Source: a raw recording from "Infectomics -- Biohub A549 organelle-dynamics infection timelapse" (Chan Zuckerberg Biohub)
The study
Live A549 human lung adenocarcinoma cells carrying fluorescent reporters were imaged in 3D over time on Mantis, a correlative label-free and light-sheet microscope. With this marker, 81 fields were filmed in each of three conditions: uninfected (well B2), dengue virus at MOI 5 (B3) and Zika virus at MOI 5 (B4).

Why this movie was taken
It is one of the 81 dengue fields, not chosen for what it shows, and may be uneventful. Left panel: fluorescence, green = CAAX-mScarlet (plasma membrane), magenta = H2B-IFP (nucleus). Right panel: label-free phase of the same field, one plane. There are 11 frames, 120 min apart, from 5 h to 25 h after infection (taking the archive's 'hours post perturbation' as the first frame); 0.260 µm per pixel. Virus was added before filming began. No channel reports which cells are infected. The fluorescence is a projection that may not span the cells' whole depth, shown with gamma 0.7 and fixed contrast; the brightest parts can saturate. Bleaching, drift and focus were not corrected. Fields of one well can overlap, so they are not independent replicates.

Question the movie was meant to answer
What, if anything, changes in the shape, membrane, nuclei and number of cells in a dengue-exposed culture over this period?

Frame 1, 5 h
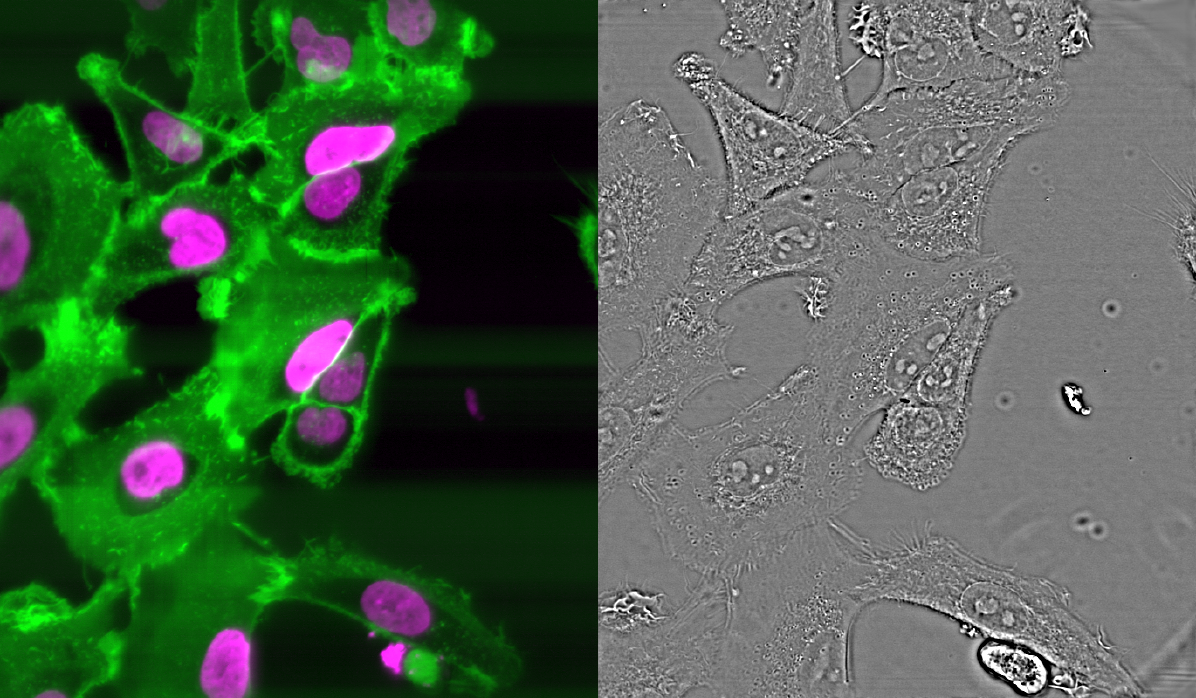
These are A549 cells, an epithelial line from human lung adenocarcinoma that crawls, divides and forms loose contacts. CAAX-mScarlet, anchored by a lipid tail to the inner face of the plasma membrane, reports cell outline, protrusions and contacts, while H2B-IFP sits in nucleosomes and reports nuclear shape, chromatin condensation and division. Dengue virus is known to enter by endocytosis and copy its RNA on remodelled ER in the cytoplasm, so neither marker sees replication directly. The experiment can show only downstream effects such as rounding, contact loss, division or death, and MOI 5 does not guarantee that any given cell is infected.

At 5 h the culture looks mostly healthy, as expected early in a dengue cycle, when little or no progeny has usually been released. The cells form a spread, subconfluent sheet bordering bare substrate, with fine protrusions and membrane-rich folds, probably ruffles, at several edges. Neighbours press together so closely that CAAX marks a sharp line between adjacent nuclei. The nuclei are in interphase, with nucleoli visible in phase; most are smooth ovals, but one bright nucleus is deeply notched and one near the top is lobed, shapes that A549 nuclei often take without infection. Their unequal H2B signal probably reflects reporter expression. One compact, refractile body with condensed H2B fragments, beside the lowest elongated cell, is probably a dead cell, too early to blame on dengue.

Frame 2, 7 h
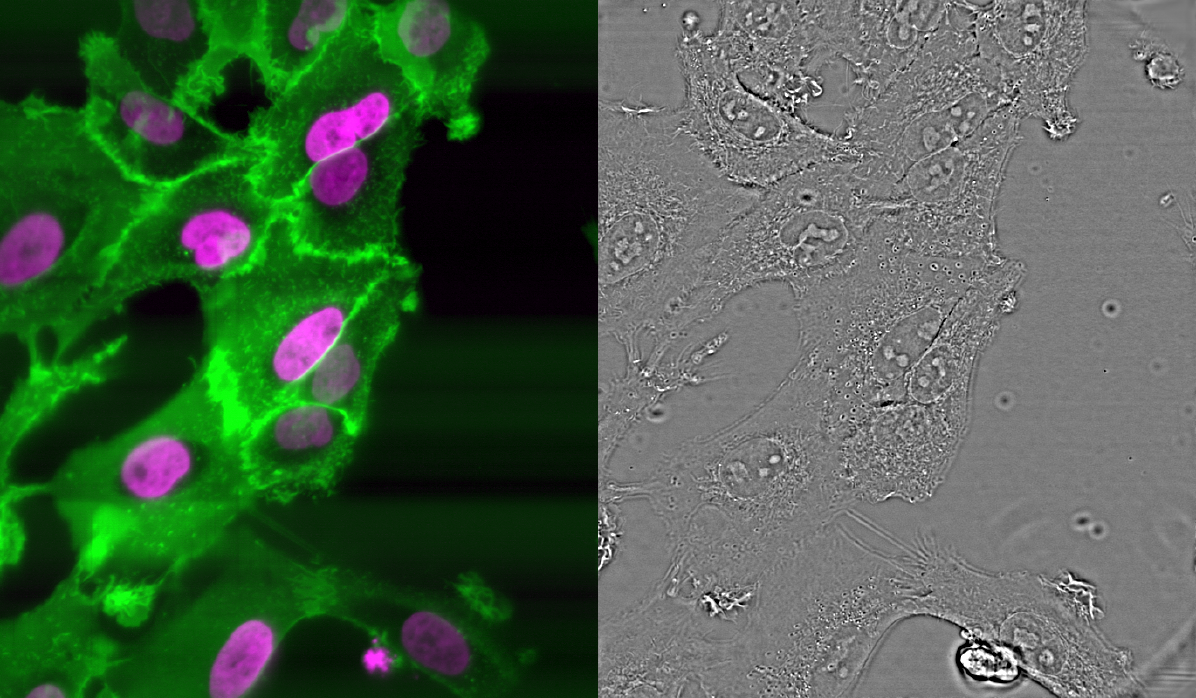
The sheet is remodelling by migration and spreading, with no sign yet of cytopathic effect. The lowest cell of the tight trio has flattened: at 5 h it was compact and granular, and now it has a broad, thin, fringed margin toward the bare substrate. The triangular cell near the top has also widened, and the large cell to its left has advanced to meet it, so CAAX now marks a continuous border where there was a gap. Actin-driven lamellipodia, stabilised by new adhesions, probably drive both changes. Elsewhere contacts loosen: a cell at the left edge has withdrawn, its nucleus leaving view and the gap there widening.

Membrane folds come and go at several margins, while the sharp contacts between paired nuclei persist. I see no mitosis or new death, and nuclei remain in interphase; the dimmer H2B in the brightest ones could be bleaching or focus. The dead body remains condensed, but its CAAX-bright part is no longer visible. Uninfected A549 cells also move this way, so none of this points to dengue.

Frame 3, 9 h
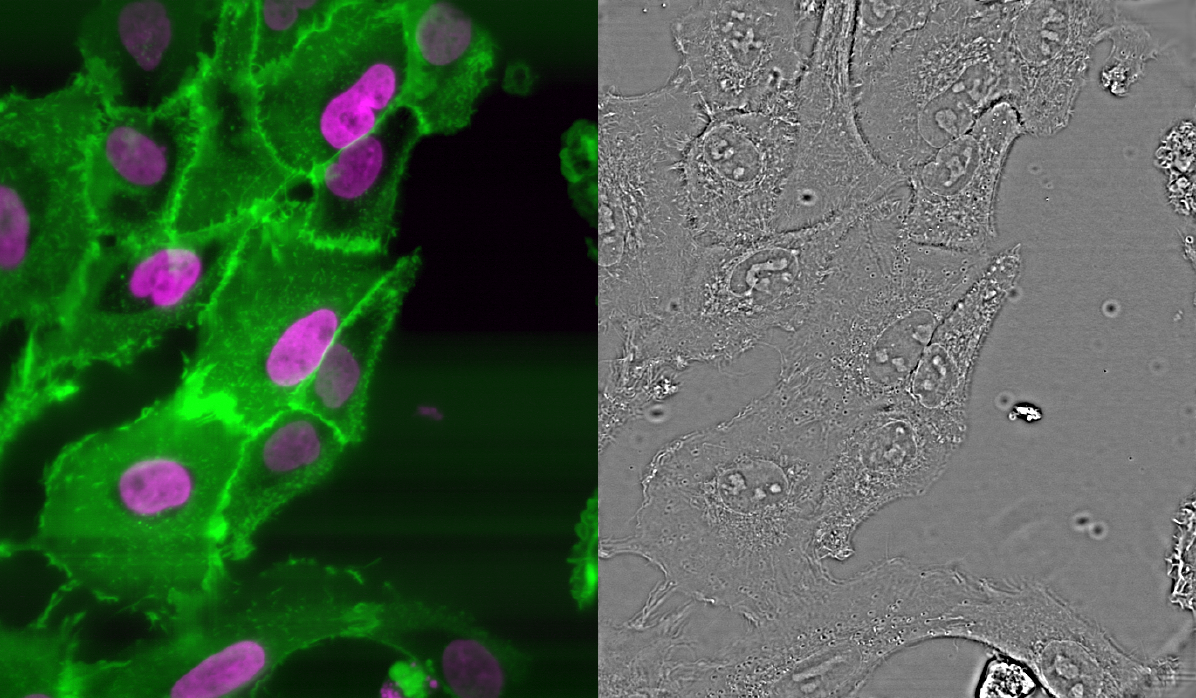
The sheet is still rearranging by protrusion and retraction, and nothing yet separates this from ordinary A549 motility. The large elongated cell beside the trio has swung its spreading front around: the dense folds at its lower end are gone, and a broad lamella with a ruffled rim now fills much of the bare gap on its far side. The trio's lowest cell has slid along it, so CAAX marks a long new contact between them. Higher up, spreading cells have closed most of the gap beside the triangular cell.

Cells facing the open substrate instead pulled in. The trio's dim middle cell now tapers to a spike, and the lower cell of the upper pair has a narrow, concave edge, probably from actomyosin contraction as adhesions release.

Ruffled margins of other cells enter across the bare area. Nuclei remain in interphase. The dead body shows CAAX again, so its absence at 7 h was not lasting membrane loss. A small H2B-positive, refractile fragment lies out on the bare substrate facing the trio, some 70 µm from the dead body. A similar fragment was there at 5 h, so it is probably old debris of unknown origin and not a new death.

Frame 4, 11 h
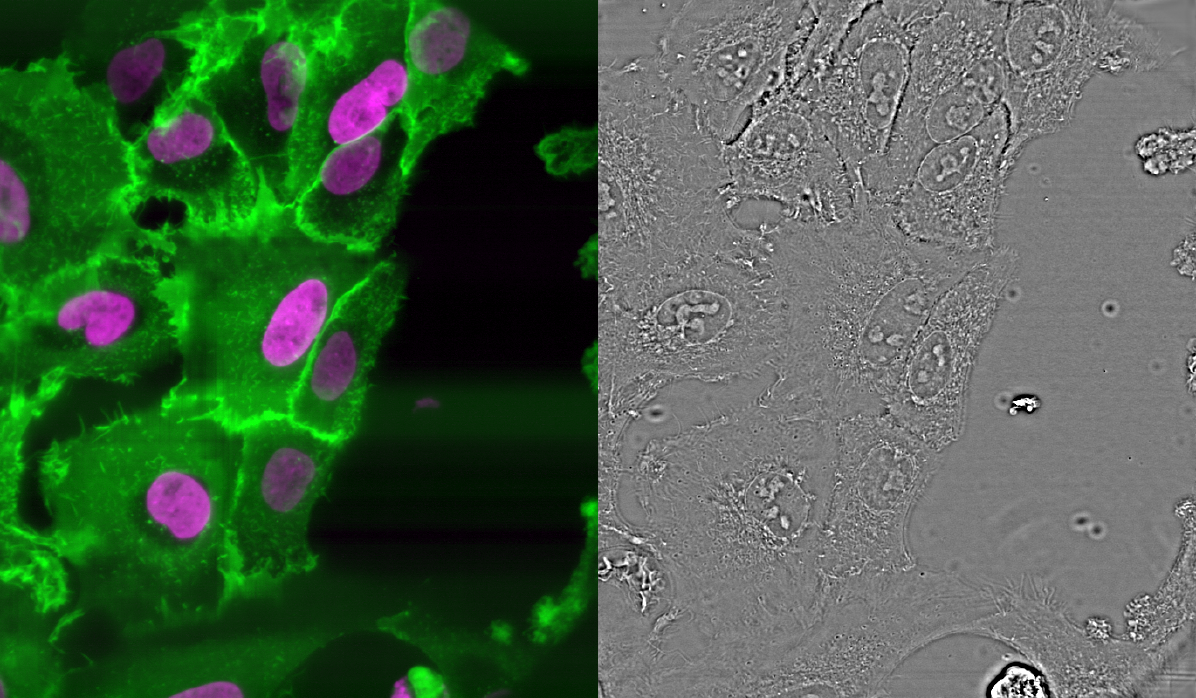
The sheet keeps trading contacts, and its free edge has re-spread. The trio's middle cell, tapered to a spike at 9 h, is now broad and blunt, so that contraction was reversible. The lowest cell has pushed downward, its nucleus following, with a broad, fringed front. The bright cell's dense folds have resolved into a narrow contact with its two lower neighbours, while new membrane folds mark its contact with the cell on its other side. That neighbour has backed away, and its already notched nucleus is now deeply indented. Cytoskeletal forces during migration could do this, though A549 nuclei are often lobed, so it is weak evidence of dengue injury.

The large lower cell's advanced margin now bears thin spikes, either filopodia or retraction fibres. Higher up, cells pack closer as another nucleus enters from beyond the field, while a small hole opens between neighbours nearby. One lower nucleus is no longer in view, probably by migration, since no new condensed H2B marks a death. I see no mitosis, rounding or other clear cytopathic effect.

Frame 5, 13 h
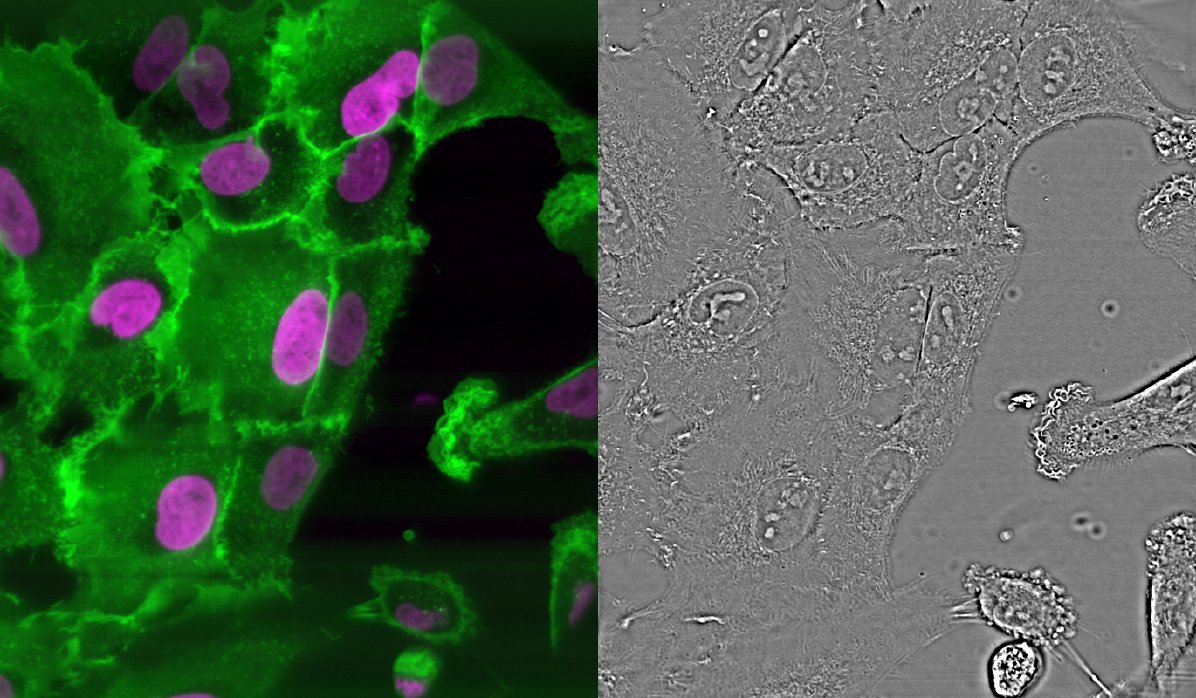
The sheet is closing its internal gaps while individual cells cross the bare substrate. The space between the large lower cell and its neighbours has almost filled, and the hole higher up has shrunk. The bright trio cell and its middle neighbour now share a straighter contact, with their nuclei pressed alongside it, probably because contractile tension and adhesion align the two cells.

The indented nucleus is rounder again, so that deformation was at least partly reversible and now argues against lasting injury. Nuclei of the upper pair have become more lobed instead, in cells that are tightly packed.

A cell entering the gap has a thick, ruffled front with its nucleus behind, the polarity of active migration. Near the dead body, a compact cell with a knobbly margin is tethered by thin strands, probably retraction fibres. It could be contracting, rounding early or moving; its irregular nucleus does not look clearly fragmented, and its origin is uncertain, so this is not yet evidence of dengue-induced death. I see no mitosis.

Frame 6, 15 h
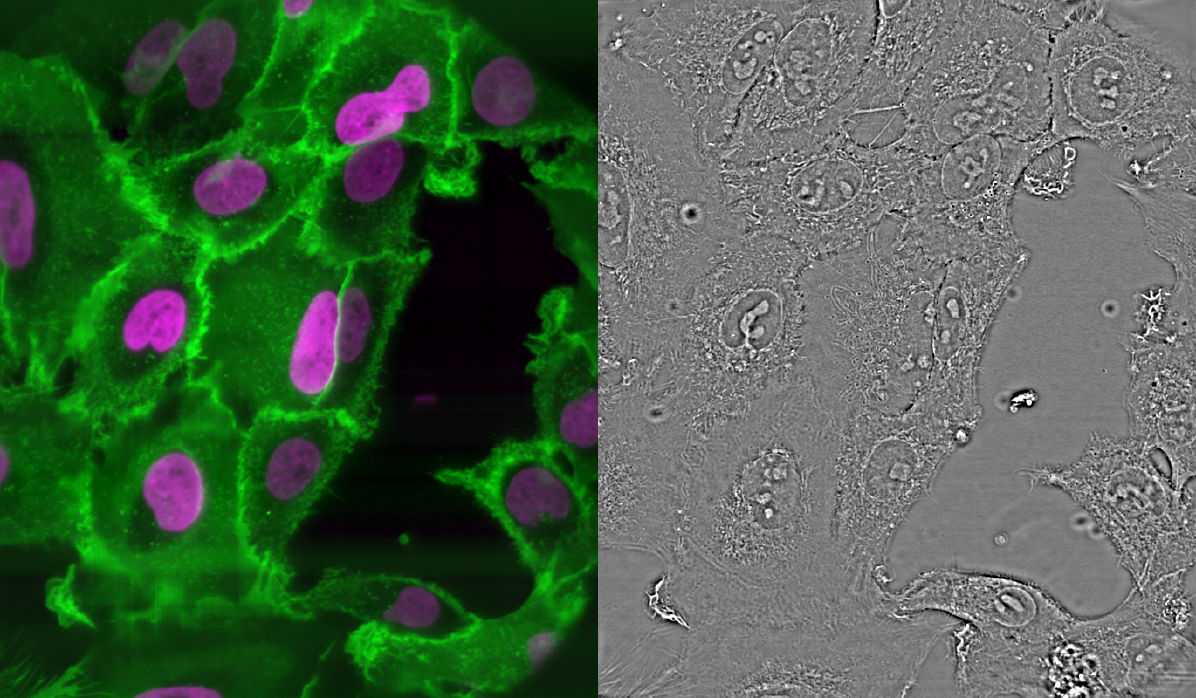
The compact, knobbly cell near the dead body has re-spread, so its 13 h shape was probably reversible contraction or incomplete attachment rather than dying. It now stretches low and thin between the sheet's lower edge and cells across the gap, with a largely smooth oval nucleus and visible nucleoli. The dead body has probably persisted but shifted about 15 µm: a rough refractile cluster now lies on the arriving cells in phase, while its CAAX cap is gone and only faint H2B flecks remain. Living cells have crawled beneath or around it, so the projection may now miss a corpse carried on top of the sheet.

Cells opposite are gathering into a cohesive margin. The thick ruffled front seen at 13 h has left its position, probably by retraction or turning, while another cell extends a pointed protrusion. At the top, a cell spreading along the edge pushes a new ruffle into the gap.

The bright trio nucleus has lengthened against its neighbour and their contact now curves, probably reflecting mutual compression. One upper nucleus is pinched into a dumbbell while the one below it is rounder; without chromosome condensation, this is not mitosis. I see no new death or clear dengue effect.

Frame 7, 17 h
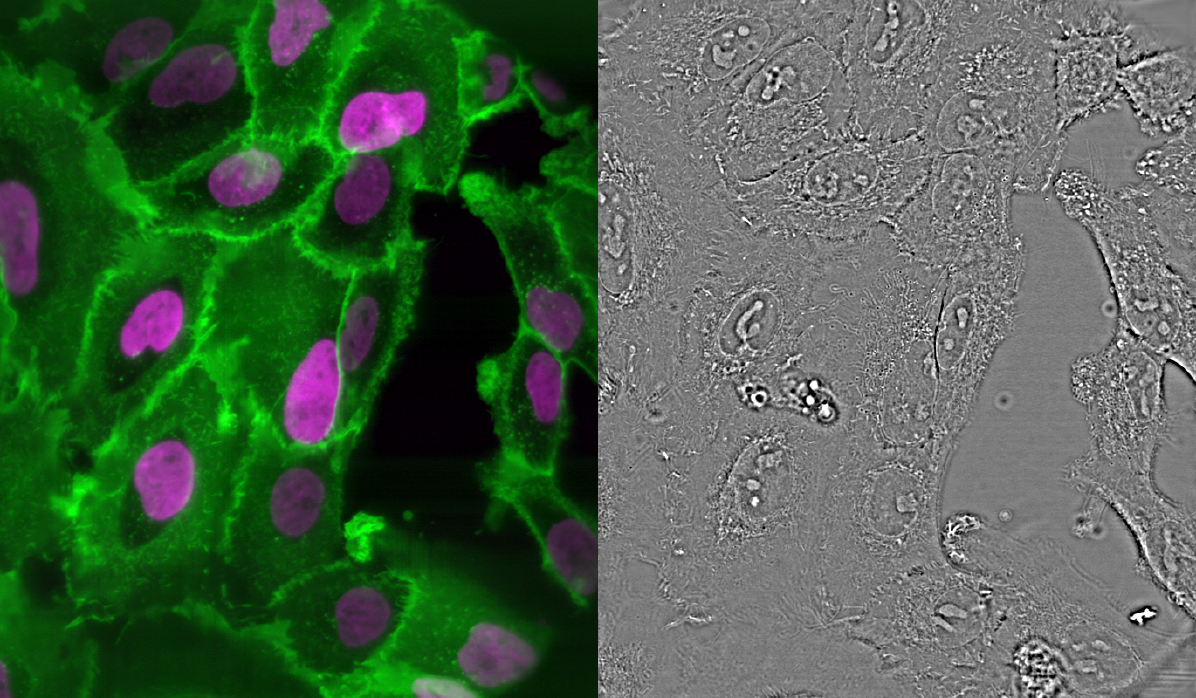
The sheet and the cells across the gap are spreading toward each other, and one cell has probably divided between frames. At the upper edge, where one spread cell had a large nucleus at 15 h, two small, granular cells with smaller H2B-marked nuclei now sit beside a new bare space. Mitosis itself was missed, so retraction and replacement by incoming cells remains possible.

The stretched lower cell has moved under the sheet and widened, while a neighbour extends a broad lamella with a ruffled tip behind it, probably driven by branched actin. Cells opposite now form a chain joined by sharp CAAX contacts. In the trio, the bright nucleus has slid down past its neighbour toward the lowest cell, and the dumbbell nucleus above has shortened, again suggesting reversible mechanical deformation.

New refractile globules lie over the large cell without obvious H2B. They could be settled debris or vacuoles, so they are not clear evidence of dengue injury.

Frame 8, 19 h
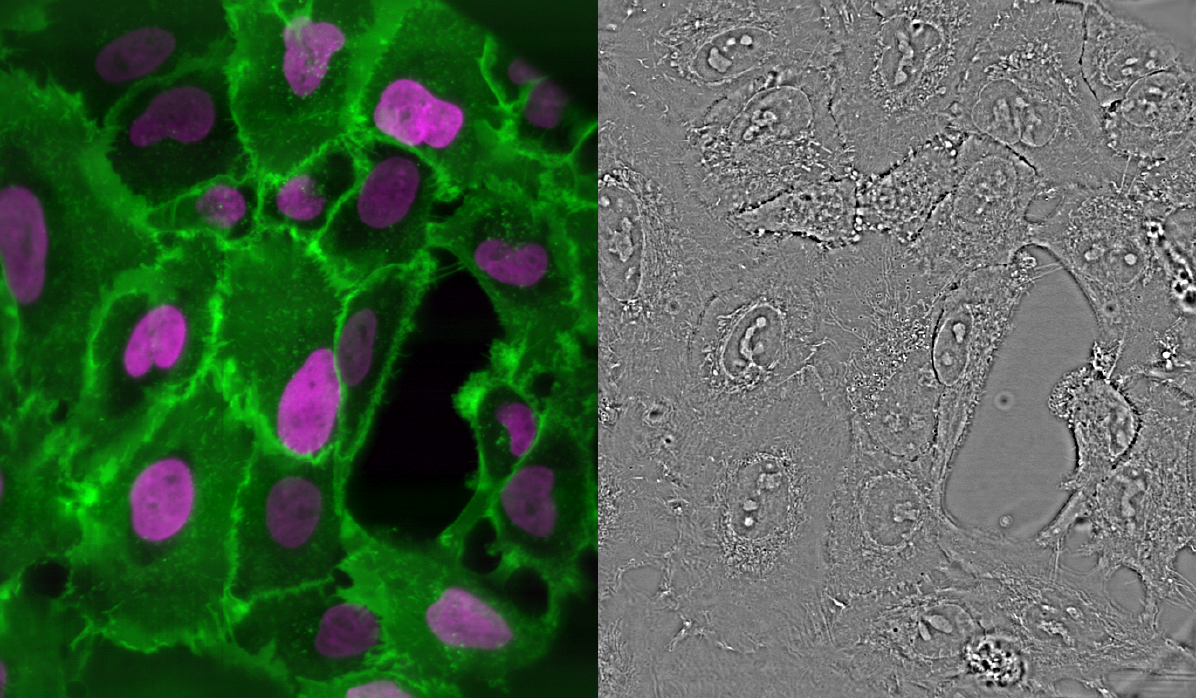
A cell in the upper sheet has almost certainly divided. At 17 h one lens-shaped cell held a single oval nucleus; now two compact, granular cells lie in nearly the same place, each with a smaller nucleus of similar H2B signal and a CAAX-marked border between them. Mitosis itself fell between frames, but this is stronger evidence than the 17 h case and shows that some cells in this dengue-exposed culture still complete the cell cycle; whether these were infected is unknown.

The gap is becoming an enclosed hole. A cell from the opposite side has spread to meet the sheet, leaving thin membrane strands across the corner, while the lower cell's lamella has sealed the bottom. Actin-driven spreading and new adhesions probably account for both.

One cell on the far margin has instead become compact and ruffled, with an indented nucleus, probably by contraction. The globules over the large cell are gone, favouring loose debris over vacuoles. I see no clear new death.

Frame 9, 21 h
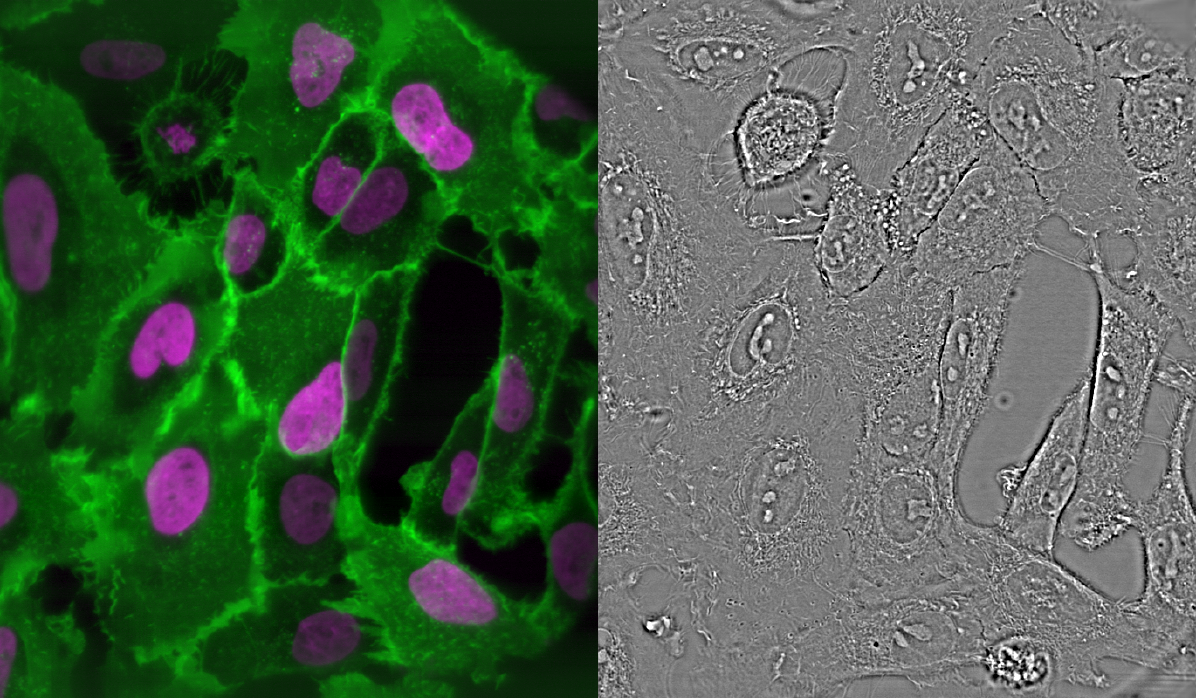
A cell in the upper sheet has rounded up, probably for mitosis, which would be the first division caught in progress here. At 19 h it was the lower of two flat neighbours, with a broad interphase nucleus. Now it is a thick, circular body tethered by radiating retraction fibres, and its H2B is one small, ragged, condensed clump, as in prometaphase or metaphase. Cortical tension probably drew it in while the fibres kept its footprint. The clump is dim, perhaps because the projection misses part of this tall cell, so early death remains possible until daughters appear.

The two cells from the presumed 19 h division are separating, and their nuclei have enlarged, fitting chromatin decondensation in early G1. Across the hole, the compact, indented cell appears to have moved down and stretched alongside a neighbour, so its contraction was reversible. The hole is now a narrow slot, while new spaces open behind these cells. None of this clearly indicates dengue injury.

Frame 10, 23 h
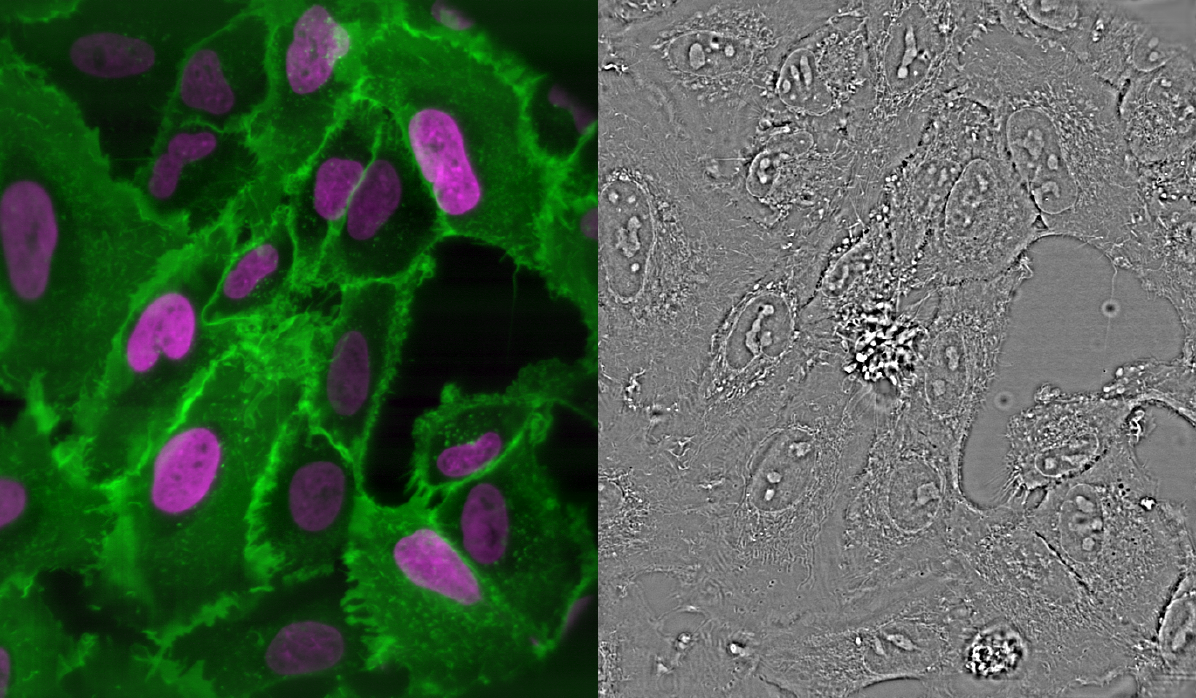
The rounded cell has divided, confirming the 21 h reading of mitosis: two small daughters now lie in its place, each with a decondensed nucleus, visible nucleoli and spreading margins. This division finished within two hours of the rounded stage being seen, though the cell's infection status is unknown.

The trio's bright cell, by contrast, has probably died. Its H2B-bright nucleus is gone, and phase shows a rough, refractile cluster of globules over its former territory, as in a blebbing apoptotic cell being extruded. CAAX marks tangled folds there, perhaps remnants or neighbours' ruffles moving in. The missing H2B could lie above the projection: elsewhere in this well, a refractile corpse that first showed H2B fragments later showed none. Mitotic rounding also remains possible, as does settled debris over a displaced cell; a similar cluster has lain on the lower sheet since 15 h. Dengue can kill A549 cells, but one loss cannot be attributed to it.

The hole has reopened as the stretched cells across it retracted, leaving a thin membrane strand; one is now compact, ruffled and rich in CAAX-positive puncta, probably endosomes.

